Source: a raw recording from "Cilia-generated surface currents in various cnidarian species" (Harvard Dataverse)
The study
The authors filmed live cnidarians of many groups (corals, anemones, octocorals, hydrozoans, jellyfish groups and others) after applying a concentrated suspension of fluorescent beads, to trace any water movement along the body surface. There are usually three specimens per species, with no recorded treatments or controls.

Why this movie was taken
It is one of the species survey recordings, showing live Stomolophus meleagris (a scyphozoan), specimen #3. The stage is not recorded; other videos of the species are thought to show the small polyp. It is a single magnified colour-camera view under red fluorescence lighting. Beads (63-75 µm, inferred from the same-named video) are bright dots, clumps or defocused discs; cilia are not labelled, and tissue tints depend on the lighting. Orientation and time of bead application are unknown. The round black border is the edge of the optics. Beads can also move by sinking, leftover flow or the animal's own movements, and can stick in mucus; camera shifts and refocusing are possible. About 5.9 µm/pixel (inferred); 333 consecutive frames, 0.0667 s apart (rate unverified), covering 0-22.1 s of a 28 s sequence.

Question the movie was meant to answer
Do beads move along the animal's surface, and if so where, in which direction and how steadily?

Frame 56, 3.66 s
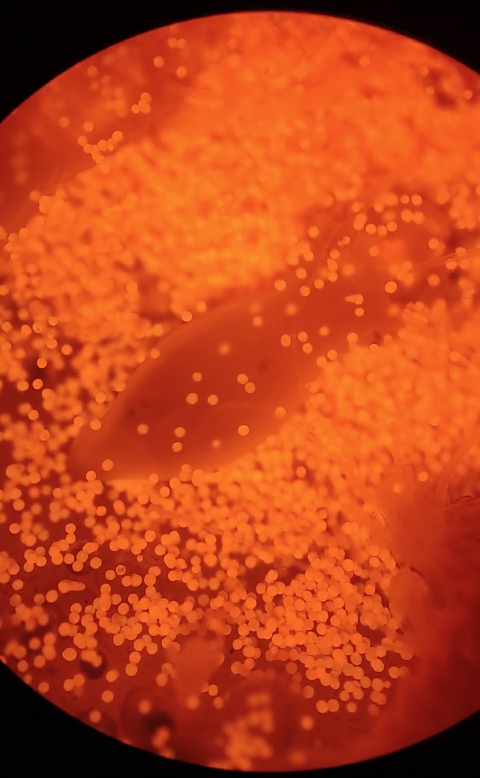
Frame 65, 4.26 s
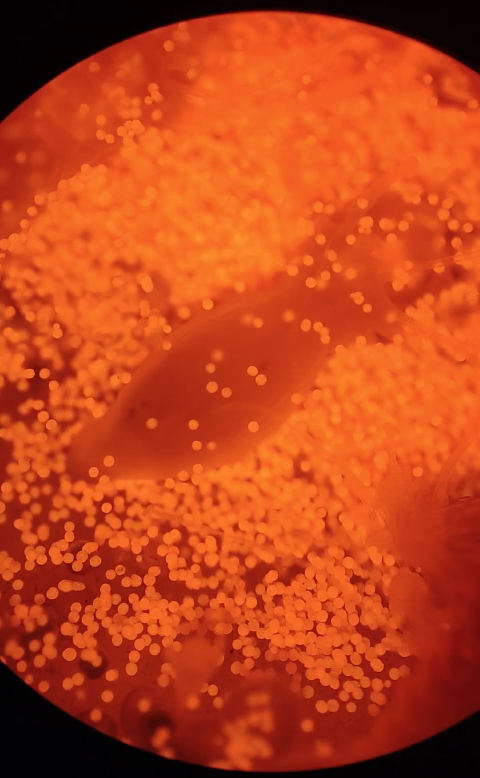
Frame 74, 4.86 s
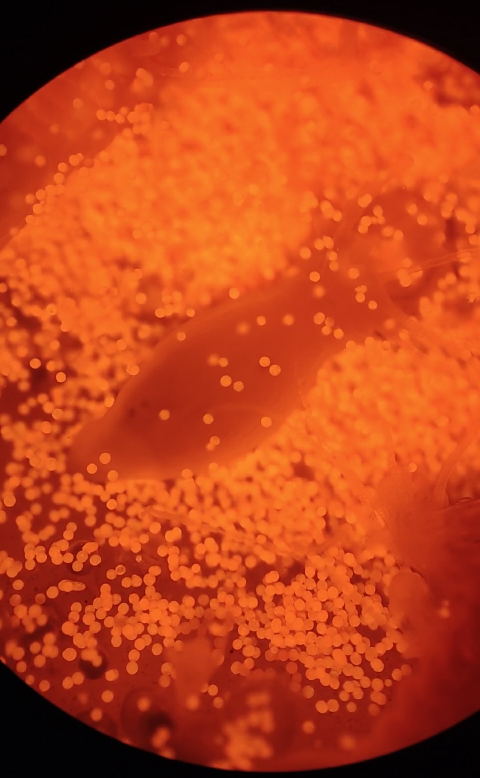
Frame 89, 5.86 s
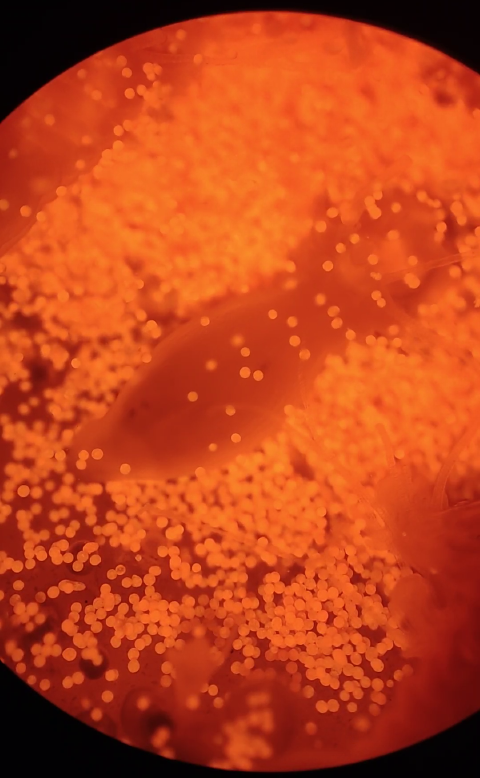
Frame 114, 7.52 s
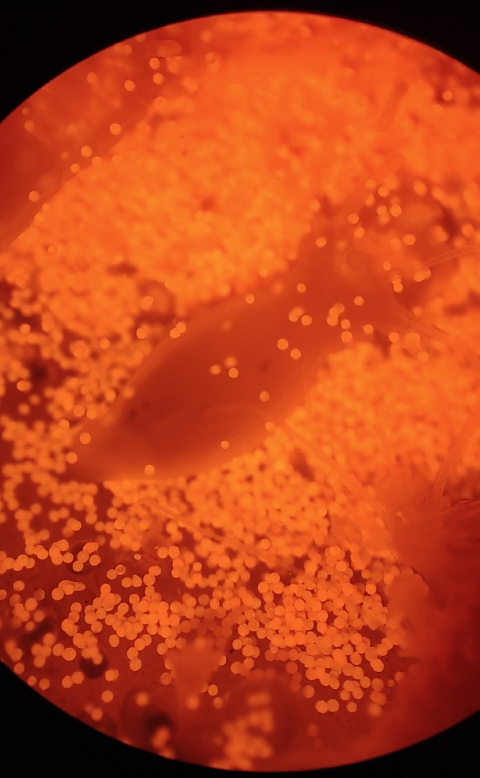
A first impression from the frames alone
A turning particle changes velocity almost steadily, as if sinking at constant speed through a linear shear layer. Across the contact sheets this particle slips tipward at about 3 s, stands still near 4.3-5.7 s, then advances by a slightly larger step in nearly every interval to 10.7 s. Velocity that rises about linearly with time is what a constant sinking rate through water with a linear velocity profile would give (established physics). A second particle that crosses from the upper flank shows a similar smooth slowing and turn between 12 and 22 s. The depth profile of the polyp's flow could therefore perhaps be read from a single-view movie, turning a puzzling reversal into a measurement of shear. My positions are rough readings; the settling interpretation is inference.

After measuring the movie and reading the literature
Drifting beads turn around above a jellyfish polyp
Over one jellyfish polyp, nine beads first drifted towards its foot and then turned towards its tentacles, mostly coming into focus as they did so, as if sinking between water layers moving in opposite directions, but their speed did not follow the simple straight line first proposed.

The first reader saw one bead over a polyp slip towards the attached tip, stop, and advance towards the tentacles with growing steps, and proposed constant sinking through a linear shear layer.

What is missing comes first. No side view, settling control or arrested-cilia control exists, so descent and the driver of the flow are inferred. And the linear form came out against the claim for this bead: it holds a plateau near -9 px/s, brakes quickly while another bead overlaps it, and then accelerates at about 3-5 px/s2. A constant-acceleration fit leaves structured residuals of 0.79 px against 0.23 px noise. Three of nine turning beads are nearly linear; four are clearly curved.

The turn itself is real, with zero speed at about 5.1 s, and it is not alone. Of 13 tracks moving tipward over this polyp, nine turn tentacleward by the same criterion; a tenth does so in too few windows, one stays tipward, one is short and one is a foot-side bead looping the other way. In eight of the nine, blur could be followed and falls as velocity rises. Among moving beads sharing place and nearly time, sharp ones are faster in 24 of 26 pairs, and the blur-velocity link survives control for position and time (partial rho -0.69, 56 beads). Static detail stays about equally sharp. Five of 19 sharpening tracks nevertheless lose tentacleward speed, so focus is not the only influence.

The best reading is that velocity depends on height and that beads come down through a footward layer into the tentacleward surface current. Beads denser than water, released above the animal and settling at under 1 cm/min, make gravity the likely cause; downward inflow is not excluded. A calibrated shear cannot be read: the blur at zero velocity differs between early and late beads, and acceleration does not scale significantly with bead radius.

What drives the footward layer is open. Off-body beads did not drift footward, but may lie at other heights; blurred beads' tipward motion fades late, so leftover flow may contribute. The other take of this specimen shows one doublet doing the same, 1 of 30 tracks; specimen 1 shows 0 of 100. The result therefore covers one specimen.

The nearest paper, the source (PMC13111671), describes foot-to-mouth currents; the passages read mention no opposite layer. Ciliary vortices with faster flow near tissue are known in corals. This is a plausible new case of a known kind, and a caution: a top-view track can reverse because a bead changes height.

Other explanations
1. Constant sinking in one linear, steady shear: fair near the turn, and 3 of 9 beads (29, 35, 46) are nearly linear, but the target and others are not. About 0.1.
2. Downward ciliary inflow rather than gravity lowers the beads: same image signature, not excluded; probably contributes.
3. Residual pipette flow: as a purely time-dependent whole-field drift, rejected, since sharp and blurred beads differ at the same place and time (24 of 26 pairs). As the source of a height-limited counterflow it is open. Off-body regions drifted up-right early and did not go footward, but those carpets may lie at other heights, so this is weak evidence. Blurred beads' median is -8 to -14 px/s before about 16 s and about zero later (few beads). Recirculation versus leftover flow: near even.
4. Spatial acceleration along the body: contributes to the late speed-up (sharp-bead medians vary from about 4 to 30 px/s with axial position), but predicts neither turn nor sharpening.
5. Refocus: unlikely, below 0.05. Static structure rms stays 9.1-10.7. A small body patch (52 px) did change, 3.4-6.7, lowest at the end, when late beads were sharpening, which is opposite to body refocus but shows the control is imperfect.
6. Bead-bead interaction: another bead overlaps the target around its turn and may sharpen its braking. Minor.
7. Tracking error: unlikely; two distinct beads are seen crossing.

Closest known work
Nearest: PMC13111671 (opened): same species and method, foot-to-tentacle current. Left as new, on the passages read: the opposite layer and the link between focus and direction.
PMC13319206 (opened by passages): ciliary vortices in black corals, with flow faster close to ciliated tissue and counter-rotating vortices; different animal, no settling-bead profile.
PMC7200650 (opened by passages): ciliary vortices 200-500 um across over coral, with arrested-cilia controls; differs in animal and imposed flow.
PMC5510807 and PMC5510810 (abstracts only): beads in ciliary flow of nasal cells, measured and modelled; not settling beads turning.

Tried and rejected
Whole-view drift, repeated frames and refocus as causes. A check's blur-velocity correlation and a check's 29 of 31 pairs included stationary texture; redone with moving tracks: same conclusion, 24 of 26 pairs. Radius scaling: not significant. Control for off-body flow recovered an imposed (-2.5, 1.5) px shift as (-2.4, 1.4). Clump and foot variances in a check change as beads move or leave, so were not used as focus measures. Checks were script errors.
PROCESSING: frames are consecutive, single-plane and not averaged; 2.25x shrinking limits the smallest measurable blur (fit floor 0.3 px). A top view hides height. Track fragmentation and the two-window criterion affect the counts. Only 22.1 of 28 s were available.

